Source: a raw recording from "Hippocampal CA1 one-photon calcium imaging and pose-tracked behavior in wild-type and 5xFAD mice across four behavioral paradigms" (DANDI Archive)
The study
A collection of one-photon miniscope recordings from dorsal hippocampal CA1 of freely moving wild-type and 5xFAD mice in open-field and contextual fear tasks, meant for asking how CA1 cells represent place, movement, objects and context across days, genotypes and treatments.

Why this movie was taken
It is one recording of many, not chosen for what it shows. Wild-type male mouse H23, 6 months old, explores a 44 x 44 cm arena with four fixed objects, day 1 of 4. GCaMP6s (AAV, CAG promoter) brightens as calcium rises in active neurons, seen through a GRIN lens. Left: fluorescence, fixed contrast. Right: local dF/F above each pixel's 30th percentile, diffuse background removed, black 0 to white +32.9%; field-wide changes show only on the left. The 59.52 s clip starts 103 s into the session: 169 frames, about 0.35 s apart, each averaging 7 of the authors' motion-corrected video; 2.12 µm per pixel; lossy compression. Scored behaviour: object 1 at 22.1-24.1 and 47.0-47.8 s; object 2 at 45.5-46.5 s; object 3 at 13.9-15.0, 27.5-29.3 and 58.9-59.5 s; object 4 at 55.6-56.7 s; rearing (auto-scored) 31.9-37.0, 37.3-37.9 and 47.7-48.4 s. The animal is not shown.

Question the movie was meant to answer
Which parts of the field change in calcium signal, when, and does any change coincide with movement, rearing, position or object visits?

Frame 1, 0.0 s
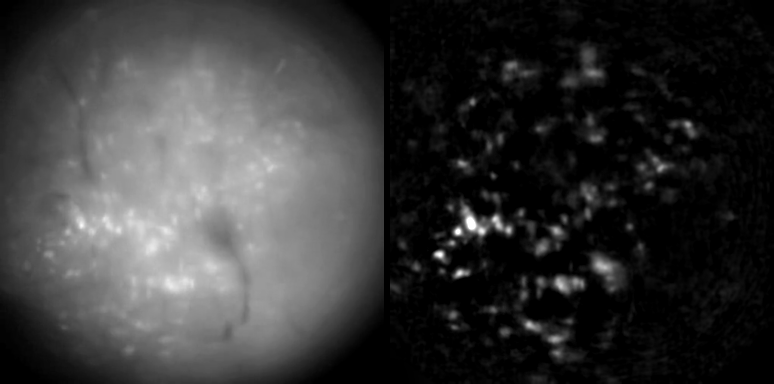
Pyramidal neurons in dorsal CA1 fire sparsely, each spike burst admitting calcium through voltage-gated channels. GCaMP6s brightens when it binds this calcium, then dims over a second or more as pumps and buffers clear it, so each bright spot reports recent bursting, not single spikes. In other work, many of these cells fire at particular places, and their firing is shaped by running, objects and context; local interneurons keep the active set small. The CAG promoter is not neuron-subtype specific, so some interneurons or glia may also contribute. The test here is whether ensembles change as the mouse explores, rears or visits objects.

At the start, CA1 is already active in a scattered subset. Soma-sized spots stand above their own baselines, the strongest in a cluster on the side of the field near the long thin vessel, with others dispersed beyond it and few at the far edge, where expression or focus may be poorer. Broader, softer patches, including one beside the thick vessel, probably mix out-of-focus cells and neuropil. Blood absorbs light, so vessels appear as dark branches. No object visit or rearing is scored now, and one frame cannot show whether these transients are rising or decaying.

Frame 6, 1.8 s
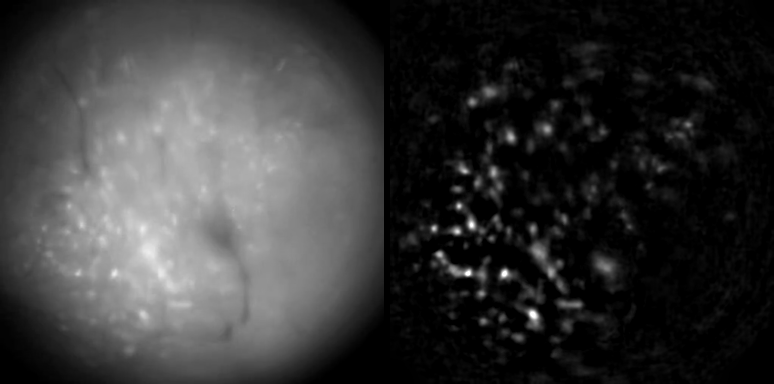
The active set in CA1 is turning over: the cells bright at the start were mostly decaying, and a partly different group has now fired. The brightest soma near the end of the thin vessel and its neighbours fade gradually through about 1.1 s, as do the group beyond the thick vessel and the bright row below. This gradual loss fits calcium being cleared after bursts that ended before or near the clip's start. From 1.4 s, new soma-sized spots rise within one or two frames among and below the old cluster, and two become among the strongest by 1.8 s. Fast onset and slower decline are typical of GCaMP6s after bursting.

An oblique band also brightens between this group and the thick vessel; it could be aligned somata, processes or out-of-focus cells. The soft patch beside that vessel persists, fading only modestly, consistent with a mixed source. No object visit or rearing is scored, so locomotion or a change in place could drive the switch, but neither is visible.

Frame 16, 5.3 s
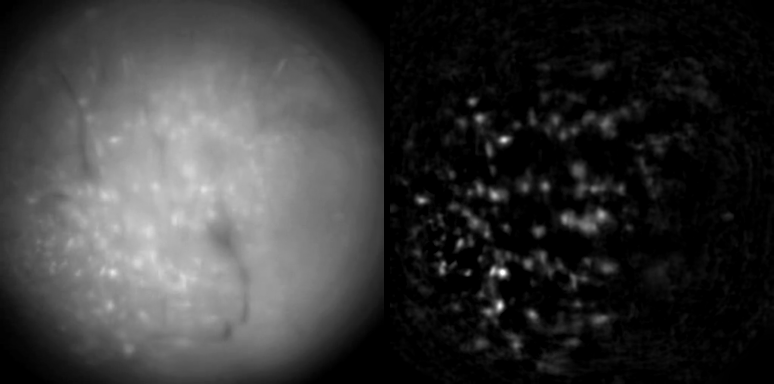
CA1 activity continues to hand over between cells, and the most obvious gains now lie around the head of the thick vessel. The lower soma that dominated at 1.8 s stays bright through 2.8 s, dims by 3.5 s and has largely lost its signal by 5.3 s. The oblique band and the short bar near it also fade after 2.8 s, as expected if bursting stopped and calcium was cleared.

One soma in the lower cluster behaves differently: it stays active throughout and strengthens again at 4.3-4.6 s alongside a close neighbour, suggesting renewed bursting. Just above the thick vessel's head, a broad patch builds from about 2.5 s, is strong at 3.5 s, then gives way by 5.3 s to another patch closer to the vessel. These are probably blurred groups of cells with neuropil. Two compact spots also appear late on the thin-vessel side.

Such sequential recruitment could reflect the mouse crossing successive places, but its path is unseen, no object visit or rear is scored, and a slight focus shift could contribute to the field-wide reshuffling.

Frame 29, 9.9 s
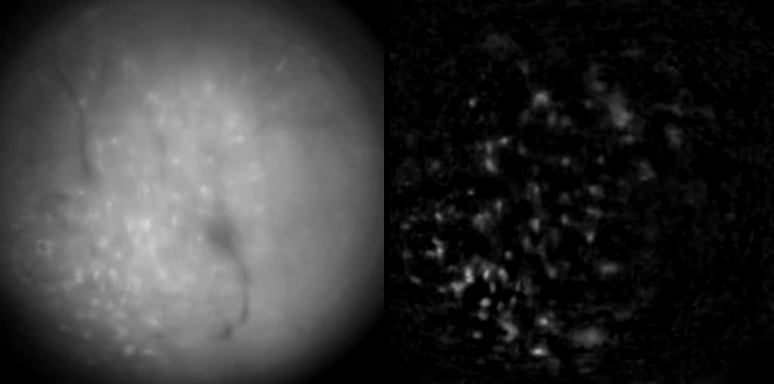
CA1's active set first gains a strong new member, then quiets. One soma on the outer side of the lower cluster begins rising at 6.0 s, is among the brightest cells by 6.7 s, stays strong through 8.5 s and has largely faded by 9.9 s. A rise within about a second and a slower fall fit a burst, or several, followed by calcium clearance.

The persistently active soma in that cluster holds its signal until about 8.5 s, longer than one brief burst would usually explain, so it probably kept firing before dimming. The patch at the thick vessel's head peaks around 6-7 s, then breaks up and fades. Another spot, toward the upper middle of the field, strengthens by 7.8 s and softens by 9.9 s.

Between 8 and 10 s the area standing well above baseline halves. Slowing does not explain this, because the mouse is scored as running at about 14 cm/s from 8 to 10 s, in the centre of the arena. Leaving preferred places while crossing it is more likely, but no visit or rear is scored. The thin vessel also loses some sharpness over these seconds, so a small focus shift may contribute.

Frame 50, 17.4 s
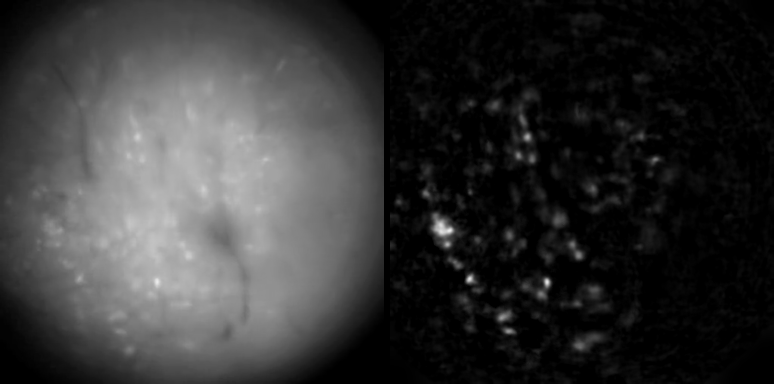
CA1 recruits two different groups of cells, one before the object 3 visit (13.9-15.0 s) and one after it, and falls to its quietest so far during the visit itself. By 11.3 s several compact somata in the lower cluster are bright together with an isolated broad spot near the top of the field. They stay strong at 12.4 s and are mostly weak by 14.9 s, as expected if a shared episode of bursting ended and calcium was cleared. The fading begins before contact, so the visit did not start it, though approach to the object might have contributed.

Raw fluorescence sinks with them, by about 8% across the whole field between 11.7 and 13.1 s, and stays low through contact as the mouse slows from about 10 to 4 cm/s. A lull in population activity fits, but blood volume or light delivery could also dim the field.

After the visit, one lower soma that had been dimming brightens again within a frame or two, by 15.6 s, which is renewed bursting. By 16.3 s a tight knot of neighbouring somata below the thin vessel has brightened and remains strong at 17.4 s, while a chain of spots in the upper middle also gains signal. Departure or a new place could drive the second group, but one visit cannot establish object coding.

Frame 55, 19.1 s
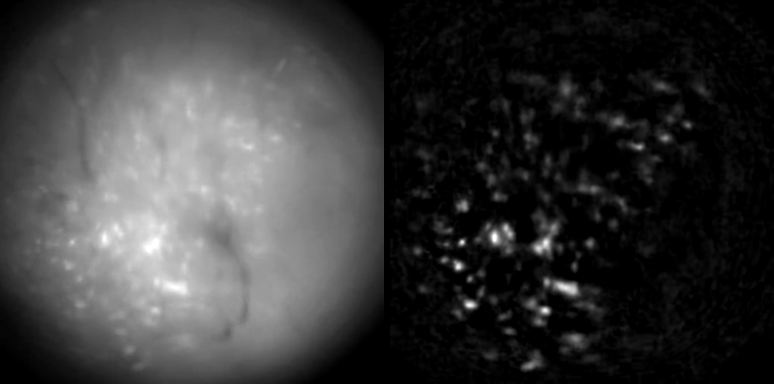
CA1 swaps one active group for a larger, more widespread one. The knot of somata below the thin vessel loses signal steadily from 17.7 s and is weak by 19.1 s, and the upper chain also fades, as expected when bursting stops and calcium is cleared.

Between that knot and the thick vessel's head, a forked structure starts brightening at 17.7 s and is strong by 18.4 s. A compact group beside it follows at 18.4-18.8 s, then a short bar below at 18.8-19.1 s, while scattered cells on the far upper side also gain signal. These staggered onsets argue against one synchronous discharge. The fork and bar span several soma widths, so they probably combine neighbouring cells or dendrites.

Raw fluorescence rises at the same time by about 7% over the whole field, including the cell-poor far edge. So the added glow is not just a halo around these cells: it probably reflects a broad rise in neuropil and out-of-focus activity, though blood volume or light delivery could add to it.

No visit or rear is scored, and object 1 contact is still 3 s away. The mouse enters the centre of the arena at 17.7 s, just as the first of these sources rises, so a new place is a plausible drive. The vessels stay equally sharp, which makes a focus shift an unlikely one.

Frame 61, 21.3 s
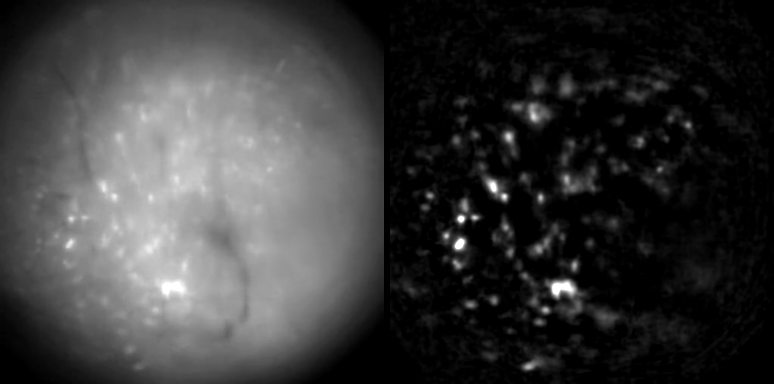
CA1 hands over again, but one site keeps firing while the rest of the last ensemble fades. The short bar brightens sharply at 19.5 s and stays near the top of the display range through 21.3 s, so its cells probably kept bursting. It now resolves into two lobes, favouring neighbouring somata over a single dendrite. The forked structure and the compact group beside it decay over about 1-2 s, and the surrounding raw glow falls with them, consistent with less neuropil and out-of-focus activity.

New cells join in sequence. A small soma near the lower end of the thin vessel rises by 19.5-19.8 s and an outer soma by 20.2 s, alongside cells in the upper middle. An elongated neighbour by the vessel's end follows at 20.5-20.9 s, and another outer soma brightens abruptly at 20.9 s. These staggered local onsets are hard to explain by focus shift alone.

All precede object 1 contact at 22.1 s, so contact did not trigger them; approach or changing place might have.

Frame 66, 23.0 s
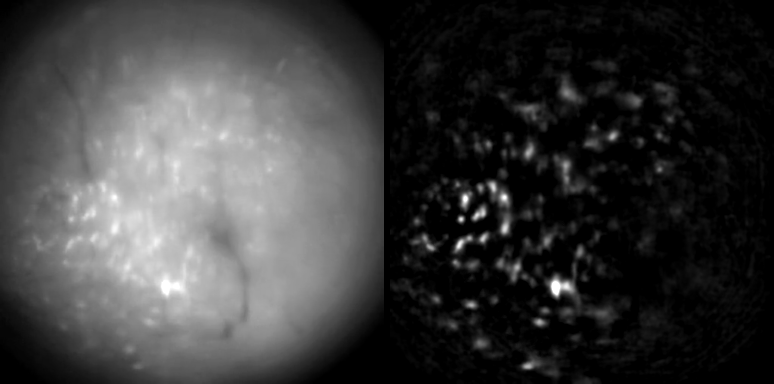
CA1 recruits a dense local group of cells as the mouse reaches object 1. A chain of spots between the lower cluster and the short bar starts gaining signal at 21.6-22.0 s. An elongated pair of probable somata below the thin vessel appears at 22.0 s, just before contact is scored at 22.1 s. Many close neighbours then join by 22.3-22.7 s, and another soma on the group's inner side brightens by 23.0 s. In other work with two-photon resolution, neighbouring CA1 place cells and object-tuned cells share no more tuning than distant ones (PMC12933062), so part of this apparent clustering may be light shared between cells in one-photon imaging; background removal may also exaggerate the ring-like outline.

Meanwhile the two outer somata and the cell at the vessel's end dim, and the bar's two lobes separate in behaviour: one stays bright while the other weakens, supporting distinct cells.

Raw fluorescence climbs again across the whole field, far edge included, so a broad rise in neuropil and out-of-focus activity probably accompanies the visit. Recruitment brackets contact, so approach, place or a change in movement could drive it as readily as the object. The thin vessel sharpens slightly from 21 to 22.7 s, so a small focus shift may contribute, but the staggered onsets favour neural activity.

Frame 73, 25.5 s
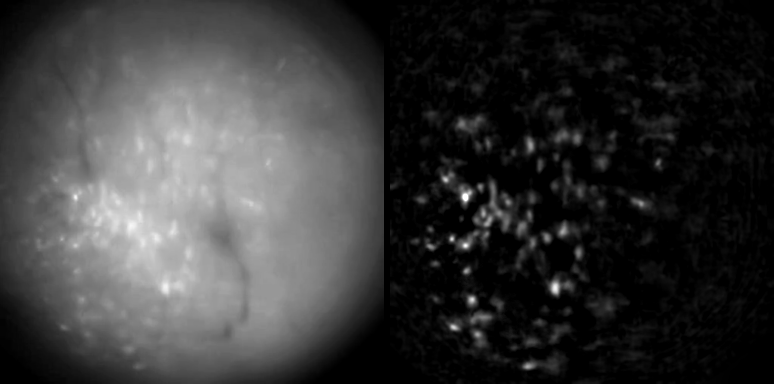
CA1 adds a second set of cells late in the object 1 visit, then quiets overall after it ends, although one site near the thin vessel fires again. The elongated inner edge of the dense group strengthens through 23.4-24.1 s. By 23.7 s, one compact soma at the group's outer lower edge and another farther down brighten abruptly; a close neighbour of the first is strong by 24.1 s, as the visit ends. All then decline gradually, fitting calcium clearance after brief bursts.

Once the mouse has left, the inner edge fragments and weakens, and the raw glow falls, suggesting less out-of-focus and neuropil activity. Yet at the end of the thin vessel, a soma-sized spot that had dimmed brightens sharply at 25.2-25.5 s, through renewed bursting or an overlapping neighbour. The short bar's persistent lobe finally decays after about four seconds near maximum.

Contact overlaps the high activity, but these cells start and stop at different times, so a shared object response is unproven; changing place or speed remains plausible.

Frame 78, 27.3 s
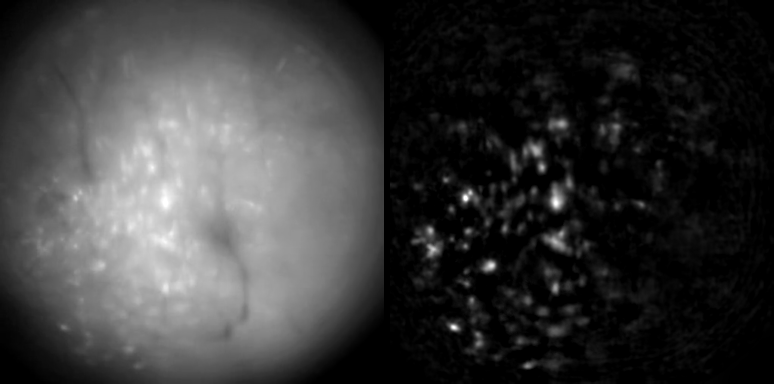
CA1 hands activity from the object 1 group to cells spread across the field, and this happens before object 3 contact at 27.5 s. The ring-like inner edge of the old group breaks up by 26.2 s, while the renewed spot at the thin vessel's end and the short bar's remaining lobe fade slowly, as expected when bursting stops and calcium is cleared.

New onsets are staggered. A soma-sized spot in the lower cluster is faint at 25.9 s, near its brightest at 26.2 s, then slowly declines. Tissue beside the thick vessel's head brightens from 26.2 s into a wedge, followed by an outer-edge group from 26.6 s. At 26.9 s a strong spot appears above the wedge and an upper chain strengthens. The wedge and the spot are broader than the compact somata, so they probably blend cells and neuropil; raw fluorescence rises around them too.

Travel toward object 3 could drive this sequence, but the path is unseen. Contact cannot have started it.

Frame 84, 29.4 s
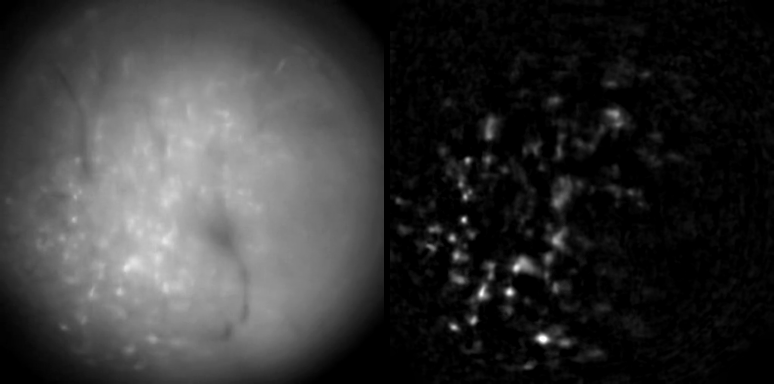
CA1 replaces its pre-contact ensemble with new cells during the object 3 visit. Contact begins at 27.5 s, but for the first half-second or so the cells already active mostly fade. The lower-cluster soma that rose at 26.2 s is down to about half its peak by 28.7 s, the outer-edge group weakens, and raw fluorescence falls over the whole field, consistent with bursting having stopped and calcium being cleared.

New activity then arrives in steps. An elongated source in the lower cluster and a compact spot below the thin vessel's end brighten at 28.3 s. The wedge beside the thick vessel, which had been fading, strengthens again at 28.3-28.7 s, so at least some of its cells fired anew. A broad patch and a small soma nearby are strong by 28.7 s, and a spot near the lower edge rises abruptly at 29.1 s, brightening further as the visit ends.

These onsets follow contact, unlike the earlier object 3 visit, when no strong ensemble was obvious, and the two visits' activity patterns show no resemblance. That inconsistency argues against a fixed object response at the population level; heading, speed or exact position may differ.

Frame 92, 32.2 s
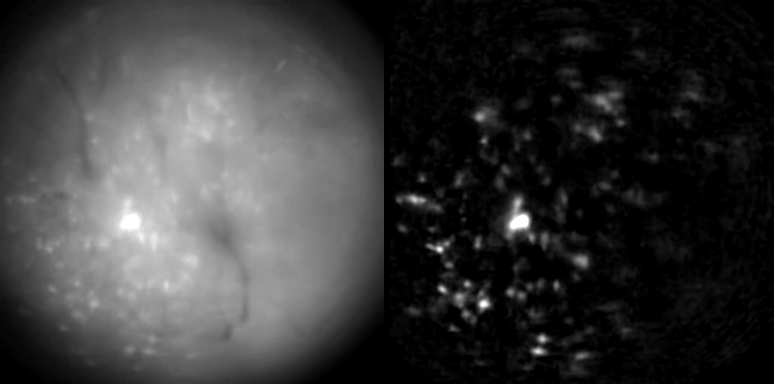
CA1 lets most of the object 3 ensemble fade, then one local source fires about as intensely as the short bar did around object 1, just as a rear begins (scored from 31.9 s). After contact ends, the broad patch and the wedge beside the thick vessel dim gradually, the lower-edge spot more slowly, consistent with calcium clearance.

Between the ends of the thin vessel and the thick vessel's head, a soma-sized spot appears at 30.1-30.5 s and holds a modest level through 31.5 s. It saturates the display at 31.9 s and has widened and gained an upward extension by 32.2 s. This two-step rise suggests moderate firing followed by intense bursting, perhaps of one neuron with scattered light and a dendrite, but recruited neighbours could also explain the spread. Raw fluorescence shows it too, so background removal did not create it.

An elongated outer source and softer upper patches also brighten by 31.9-32.2 s. The mouse slows from about 7 to 2 cm/s as it rears in the centre of the arena. Since the source was active more than a second before the rear, preparation, slowing, place or coincidence remain possible.

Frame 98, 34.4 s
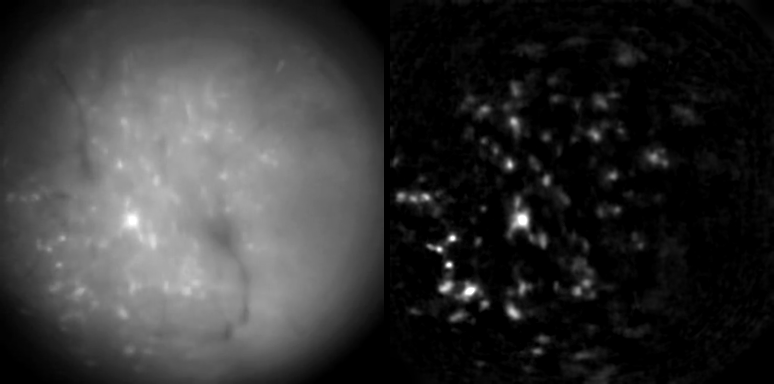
CA1's most intense source eases although the rear continues, so its activity does not simply track time spent upright. The bright area shrinks by more than half over about 2 s, from a broad, saturated blob to a round, soma-sized core with short arms above and below; the core itself stays at the display limit, so it may still be firing. Fading around one fixed core supports a single strongly bursting neuron at its centre. The arms could be dendrites, but neighbouring cells or scattered light remain possible.

Other cells meanwhile join in steps. An outer soma in the lower cluster brightens at 32.6 s and stays strong. A larger turnover comes at 34.0 s, about 2 s into the rear, when a lower-cluster group, a spot below it, a chain between the two vessels and a patch on the far side all gain signal within a frame or two. The vessels keep their sharpness across this step, so a focus shift is an unlikely cause; head movement or posture could drive it.

Against these local gains, raw fluorescence falls by about 8% across the entire field, far edge included, from 31.9 to 34.4 s. The mouse is almost stationary, near 2 cm/s, so the dimming probably reflects less neuropil and out-of-focus activity, though blood volume or light delivery could contribute.

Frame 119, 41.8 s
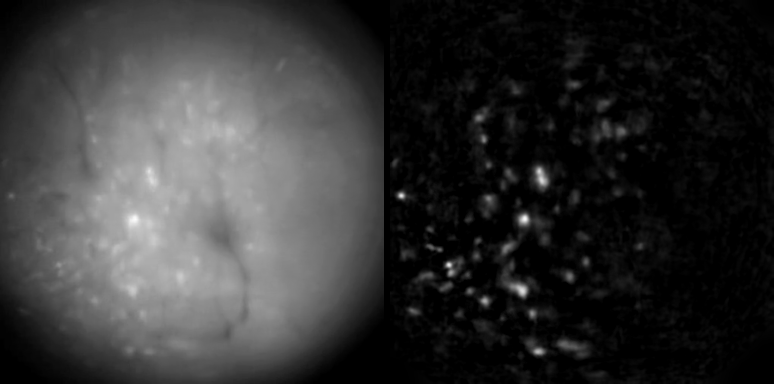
CA1 keeps a rearing ensemble active for several seconds by firing it repeatedly, while the field as a whole goes dim. The intense central source stays at one fixed core through 41.8 s, about ten seconds after its surge. It sinks and recovers more than once, regaining strength at about 36.5 s, 38.6-39.3 s and 41.8 s, which points to renewed bursts rather than slow clearance from one. An outer lower-cluster soma does likewise, rekindling sharply at 35.8 s and again at 38.3-38.6 s.

Raw fluorescence falls everywhere to its lowest in the clip so far at about 36 s, some 13% below its level when the rear began, then partly recovers by 37.9 s. The mouse moves at only 2-5 cm/s throughout, so low locomotor drive could lower neuropil activity; blood volume or light delivery could also dim the field.

Other cells turn over. The chain between the vessels and the far-side patch fade by 38.3 s. Several somata below the central source and in the lower cluster brighten at 37.6-37.9 s, in the last moments of rearing (37.3-37.9 s), and most soon weaken. An oblique streak, perhaps a dendrite or adjoining cells, follows at 39-40 s, and a two-lobed source above the central cell peaks near 41 s. Descent or a change of posture fits the first of these gains better than running, and no visit is scored.

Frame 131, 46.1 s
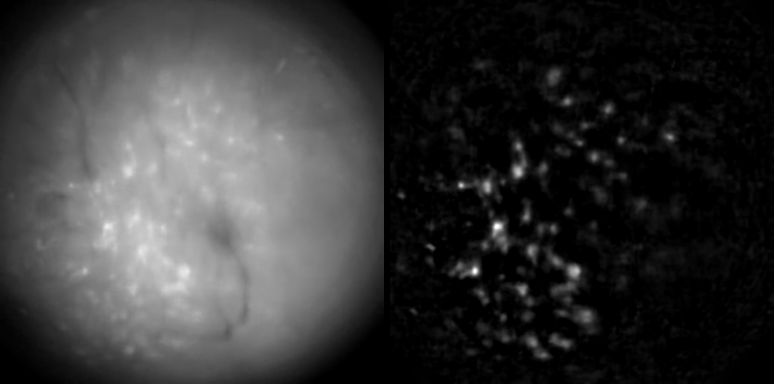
CA1 hands its central activity to new cells before the mouse reaches object 2, and turnover continues during the visit, scored from 45.5 s. The long-active central source dims by 43.2 s and keeps dimming. A source about one soma width above it brightens at 43.9 s and peaks at 44.6 s, so what looks like an upward-stretched recovery is probably a close neighbour taking over. The two-lobed source higher up has mostly faded by 43.2 s.

Two lower-cluster somata stand out. One peaks at 43.2 s and declines, while another saturates abruptly at 44.3-44.6 s and remains bright at 45.3 s. A source below the central cell emerges at 43.9 s, peaks at 44.3-44.6 s, then decays as calcium clears, and a softer patch near the lower edge rises with it. Raw fluorescence has recovered over the whole field since 41.8 s as the mouse speeds up from about 5 to 11 cm/s, suggesting that neuropil activity returns with movement.

By 46.1 s, a soma beside the central source, already active before contact, is strongest, whereas a rounded source nearer the thick vessel rises mainly from 45.7 s. Only the latter clearly follows contact; place or slowing could equally drive it.

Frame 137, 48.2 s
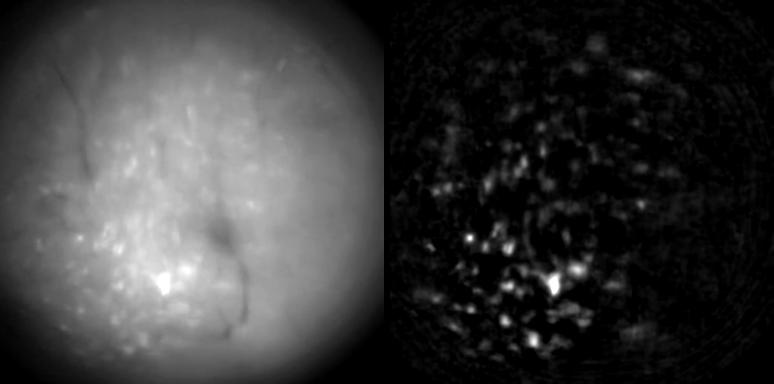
CA1 again fires an intense local source as the mouse goes from object 1 contact (from 47.0 s) into a rear (from 47.7 s), and it does so at a site it used before. On the thin-vessel side of the thick vessel, beside the rounded source noted earlier, a soma-sized core rises at 47.5 s, saturates the display by 47.8 s and remains saturated at 48.2 s. The core lies where the persistent lobe of the short bar stood, the one that stayed near maximum from 19.5 to 23.4 s around the first object 1 visit. Strong bursting of the same neuron on both occasions is likely; an overlapping neighbour cannot be excluded, and the taper now widening above the core could be a dendrite, scattered light or another cell. The site began firing almost 3 s before the first contact but about half a second after this one, so place near object 1 fits at least as well as touch. It lies well away from the source that surged around the earlier rear, so rearing did not simply re-engage that cell.

A compact outer soma also rises at 47.5-47.8 s, and a lower-edge spot strengthens, while the soma strongest at 46.1 s and upper cells fade. Raw fluorescence rises across the whole field, so these local gains ride on a broader increase. Apart from the shared site, the two object 1 visits recruit unrelated patterns.

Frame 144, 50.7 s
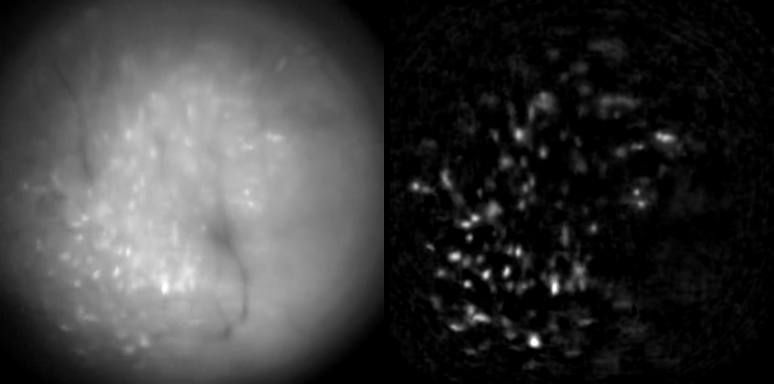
CA1 lets its intense source decline after the rear ends (48.4 s), then brings up a scattered set of cells about two seconds later. The saturated source contracts from 48.5 s to a narrow upright core that is still bright at 50.7 s, consistent with slow calcium clearance, perhaps with some continued firing. Its rounded neighbour peaks at 48.5-48.9 s, then fades and breaks into small separate elements, suggesting that it blended several cells or processes. Raw fluorescence dips over the whole field by 48.9 s, then climbs back by 50.7 s.

Other cells keep their own timing. A compact pair beyond the thick vessel brightens by 48.9 s and persists, the lower-edge spot stays strong and is brightest at 50.3-50.7 s, and an outer soma rises by 48.9 s but is weaker by 50.7 s.

From 50.3 s, several lower-cluster somata brighten, followed by cells near the thin vessel's end, in the upper middle and on the far upper side. The mouse left the centre for the wall at 49.4 s at a moderate 6-8 cm/s, so a new place fits better than a burst of running; no visit or rear is scored. Somata stand out more crisply across the field, but the vessels do not sharpen, so a focus shift is not needed to explain the gain.

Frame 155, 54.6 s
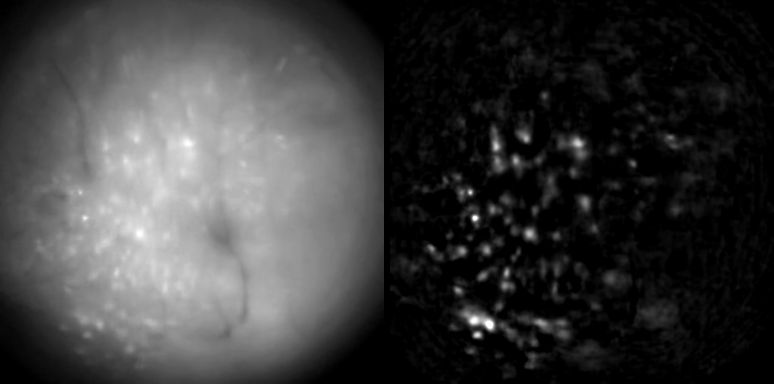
CA1 passes activity through several local groups before the mouse reaches object 4 at 55.6 s, so contact cannot have started them. By 51.4 s a hook-shaped cluster at the thin vessel's end and a broad upper-middle source have brightened. Most of the hook fades over the next 2-3 s, but one compact soma inside it strengthens by 52.4-53.1 s and is still bright at 54.6 s, probably through continued bursting. The source that surged around the second rear sinks to a faint remnant, while the old lower-edge spot and the pair beyond the thick vessel also fade, as calcium is cleared.

Replacements arrive in steps: a lower-edge soma by 53.1 s, two upper sources by 53.9 s, then by 54.6 s a near-saturated lower-edge pair, a central soma and another strong upper source. Raw fluorescence rises by about 7% over the whole field, far edge included, suggesting a broad gain in neuropil and out-of-focus activity.

The mouse runs fastest at 52-54 s, about 16 cm/s along the wall, and enters a corner at 54.1 s as it slows to about 7. The strongest recruitment comes in the corner, after the run, so speed alone does not explain it; place or approach to object 4 fits better, and the staggered onsets argue against focus.

